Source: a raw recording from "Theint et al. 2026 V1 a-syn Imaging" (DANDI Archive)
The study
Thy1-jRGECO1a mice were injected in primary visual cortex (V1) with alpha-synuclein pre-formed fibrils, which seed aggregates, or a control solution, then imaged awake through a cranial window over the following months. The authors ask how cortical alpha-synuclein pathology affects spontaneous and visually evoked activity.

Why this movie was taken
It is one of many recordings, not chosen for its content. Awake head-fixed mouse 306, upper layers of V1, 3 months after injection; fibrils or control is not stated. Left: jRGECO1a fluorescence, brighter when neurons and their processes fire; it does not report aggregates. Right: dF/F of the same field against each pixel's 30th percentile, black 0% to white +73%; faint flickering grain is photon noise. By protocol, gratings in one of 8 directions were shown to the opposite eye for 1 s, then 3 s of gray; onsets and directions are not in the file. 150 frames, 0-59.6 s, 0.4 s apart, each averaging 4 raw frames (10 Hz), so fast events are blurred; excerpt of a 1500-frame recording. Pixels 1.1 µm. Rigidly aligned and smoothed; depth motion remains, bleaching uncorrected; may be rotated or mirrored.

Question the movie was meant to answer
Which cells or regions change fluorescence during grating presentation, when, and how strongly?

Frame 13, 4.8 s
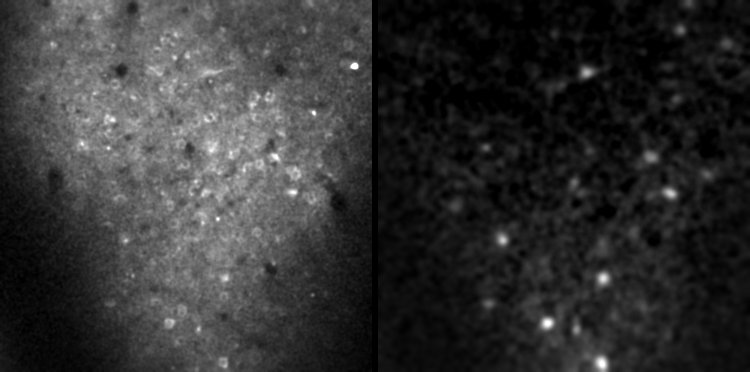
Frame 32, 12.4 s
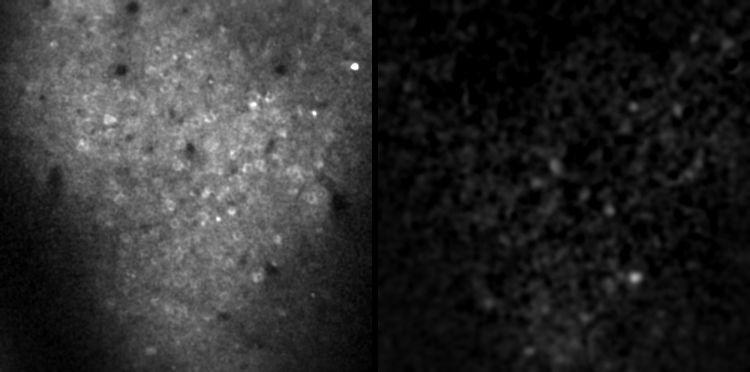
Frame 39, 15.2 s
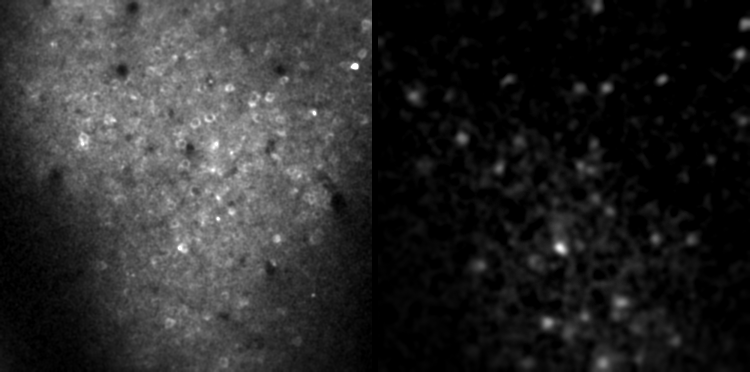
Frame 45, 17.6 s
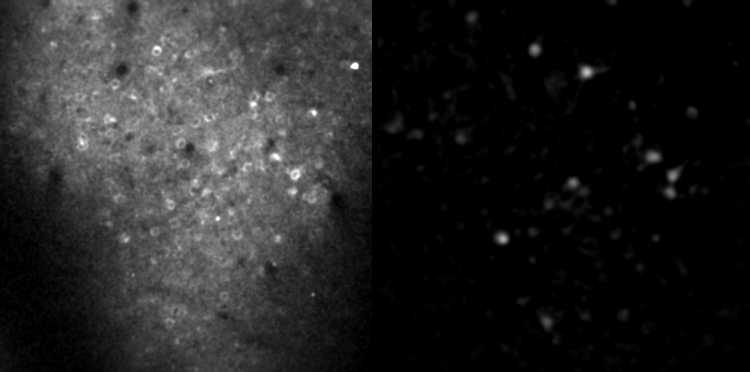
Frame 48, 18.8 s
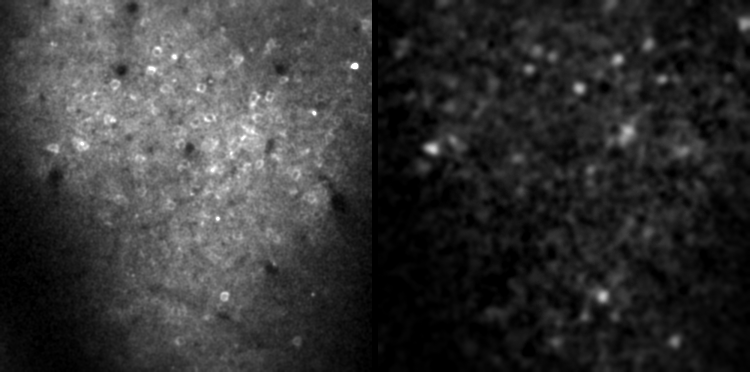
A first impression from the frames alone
Ensemble recurrences at lags of exactly eight presentations hint at the hidden stimulus order. If flashes mark gratings, the full ensemble at 4.8 s returns at 36.8 s, exactly 32 s or eight presentations later. The full ensemble at 16.8 s returns in part at 48.8 s, also eight later. Eight directions were used, so a fixed repeating order, or similar ordering across blocks, would do this. Within one block, 4.8 and 16.8 s could be the two opposite directions of one orientation. The test is not clean: 20.8 s led by one lower soma is not reproduced at 52.8 s, and 24.8 s is not reproduced at 56.8 s. If it holds, the missing direction labels could partly be recovered from the neurons.

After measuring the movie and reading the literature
Neurons hint at a hidden eight-step stimulus cycle
Although the recording does not say which moving stripes were shown when, the pattern of active visual-cortex neurons tends to come back every eighth presentation in two of three mice, as expected if the eight stripe directions were shown in the same repeating order.

Neurons in mouse visual cortex prefer particular directions of moving stripes. If the stripes come in a fixed repeating order, the pattern of active cells should return each time the order restarts. The first reader saw one group of cells return after eight presentations and suggested that this reveals the missing stimulus order.

The timing basis is sound. A corner without labelled cells brightens every 4.0 s, as stray screen light would. The named cells respond at 4.8, 16.8, 36.8 and 48.8 s, but also, more weakly, at 24.8 and 28.8 s, and one of their three testable returns fails. Alone they are weak evidence: shuffled orders match them 12% of the time.

The wider population makes the case. Across 146 active spots, patterns eight presentations apart are more alike than other pairs by 0.39 in correlation (p = 0.0004). The excess remains without the ensemble and its main presentations, vanishes in the gray period, and appears in spots picked from the average image regardless of activity. It is not uniform: four of seven late presentations match best exactly eight earlier, and the other three match three or five positions away. With other windows or weighting it weakens (p = 0.063 at worst among stimulus windows). Flash strength and lateral motion do not recur at lag eight.

Two of three grating movies show it. Mouse 1148 repeats the excess (0.39, p = 0.0002). Mouse 828 does not, at any phase, although its activity follows the stimulus. Its patterns vary no more during stimuli than during gray, so that clip could hardly reveal an order. Of 30 spontaneous tests, three reach p below 0.05, all in mouse 627 and weaker; none of 20 in the original mouse do.

The two positive mice also agree at shorter lags (profile correlation 0.92). Keeping period eight and shuffling positions leaves p = 0.015 with flash-aligned windows, but up to 0.26 with others. A shared sequence is plausible, not proven.

For these two movies a repeating eight-step order is about 87% likely; a common one, about 65%. The recurrence is seen; the fixed direction order is inferred, and opposite directions at 4.8 and 16.8 s remain a guess. Processing has no eight-presentation period, but the 60 s excerpt leaves only seven pairs. The full recordings or the stimulus log would settle it.

The biology is ordinary: tuned neurons respond repeatably. Recovering hidden variables from population structure is established (PMC6802184). The source paper could not be opened and may already state the order.

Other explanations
1. Independent random order with lucky recurrence. For: 7 pairs per clip; ensemble alone p = 0.12; mouse 828 negative. Against: p = 0.0004 without the ensemble, and the lag was fixed in advance when mouse 1148 was tested. About 6%.

2. Block-randomised order in which two blocks happened to align. Test: shuffle the second block only; p = 0.0014 in each of the two positive mice, p = 0.26 in mouse 828. Partial alignment of blocks is not excluded. About 5%.

3. Stray light or motion recurring at lag 8. Against: local background subtracted; flash amplitude lag-8 r = -0.28; frame shift r = -0.46 and -0.31; patches away from active cells show -0.02 and 0.08 raw lag-8 similarity (the latter is slightly positive in mouse 1148). Motion in depth was not measured. Under 2%.

4. Spontaneous rhythm near 32 s. For: mouse 627 spontaneous gives p = 0.022-0.029 at three of ten phases, and a broad bump near 31 s. Against: smaller excess (0.20 at most), broad, and absent in both mouse 306 spontaneous movies. About 2%.

5. Processing. Averaging 4 frames, the dF/F baseline, smoothing and rigid alignment have no 8-presentation period, and spontaneous clips processed in the same way lack a sharp 32 s peak. Excerpting to 60 s cannot create the peak but limits it to 7 pairs and two blocks.

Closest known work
Nearest opened: PMC6802184 (Rubin et al. 2019; passages): unsupervised structure of population activity recovers position and head direction without behavioural labels. Same: recovering an unrecorded variable from recurring population patterns. Different: spatial circuits. Left as new: only the application to a lost grating order in this dataset.

PMC11015011 (2024; opened, passages): unsupervised V1 ensembles in awake mice with small trial-to-trial variability and high orientation selectivity. Same biological basis. Different: stimuli known.

PMC9981605 (2023; opened, passages): predictable rotating versus random grating orders change V1 gain. Shows why order could matter. Different: order designed and known.

PMC8643497 (2021; opened, passages): in vivo cortical activity in an alpha-synuclein seeding mouse. Closest disease model; the returned passage concerns whisking states, not gratings.

PMC12324519 (source; could not be opened).

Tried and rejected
Lag eight from the four-cell ensemble alone (p = 0.12). Averaging whole 4 s cycles (0.05, p = 0.20) or gray windows. Choosing the main movie's stimulus phase by strongest mean activity: it picked a gray phase, where lag 8 is null (p = 0.50), so the dark-corner flash was used. In mouse 1148 the phase came from strongest mean activity, which coincides with its dark-area peaks. Rescuing mouse 828 with other thresholds, windows and mean-image spots: no clear lag-8 peak. Matching the order of mouse 306 to mouse 828 (p = 0.88-0.99). Inferring opposite-direction pairs: the mice agree only partly.

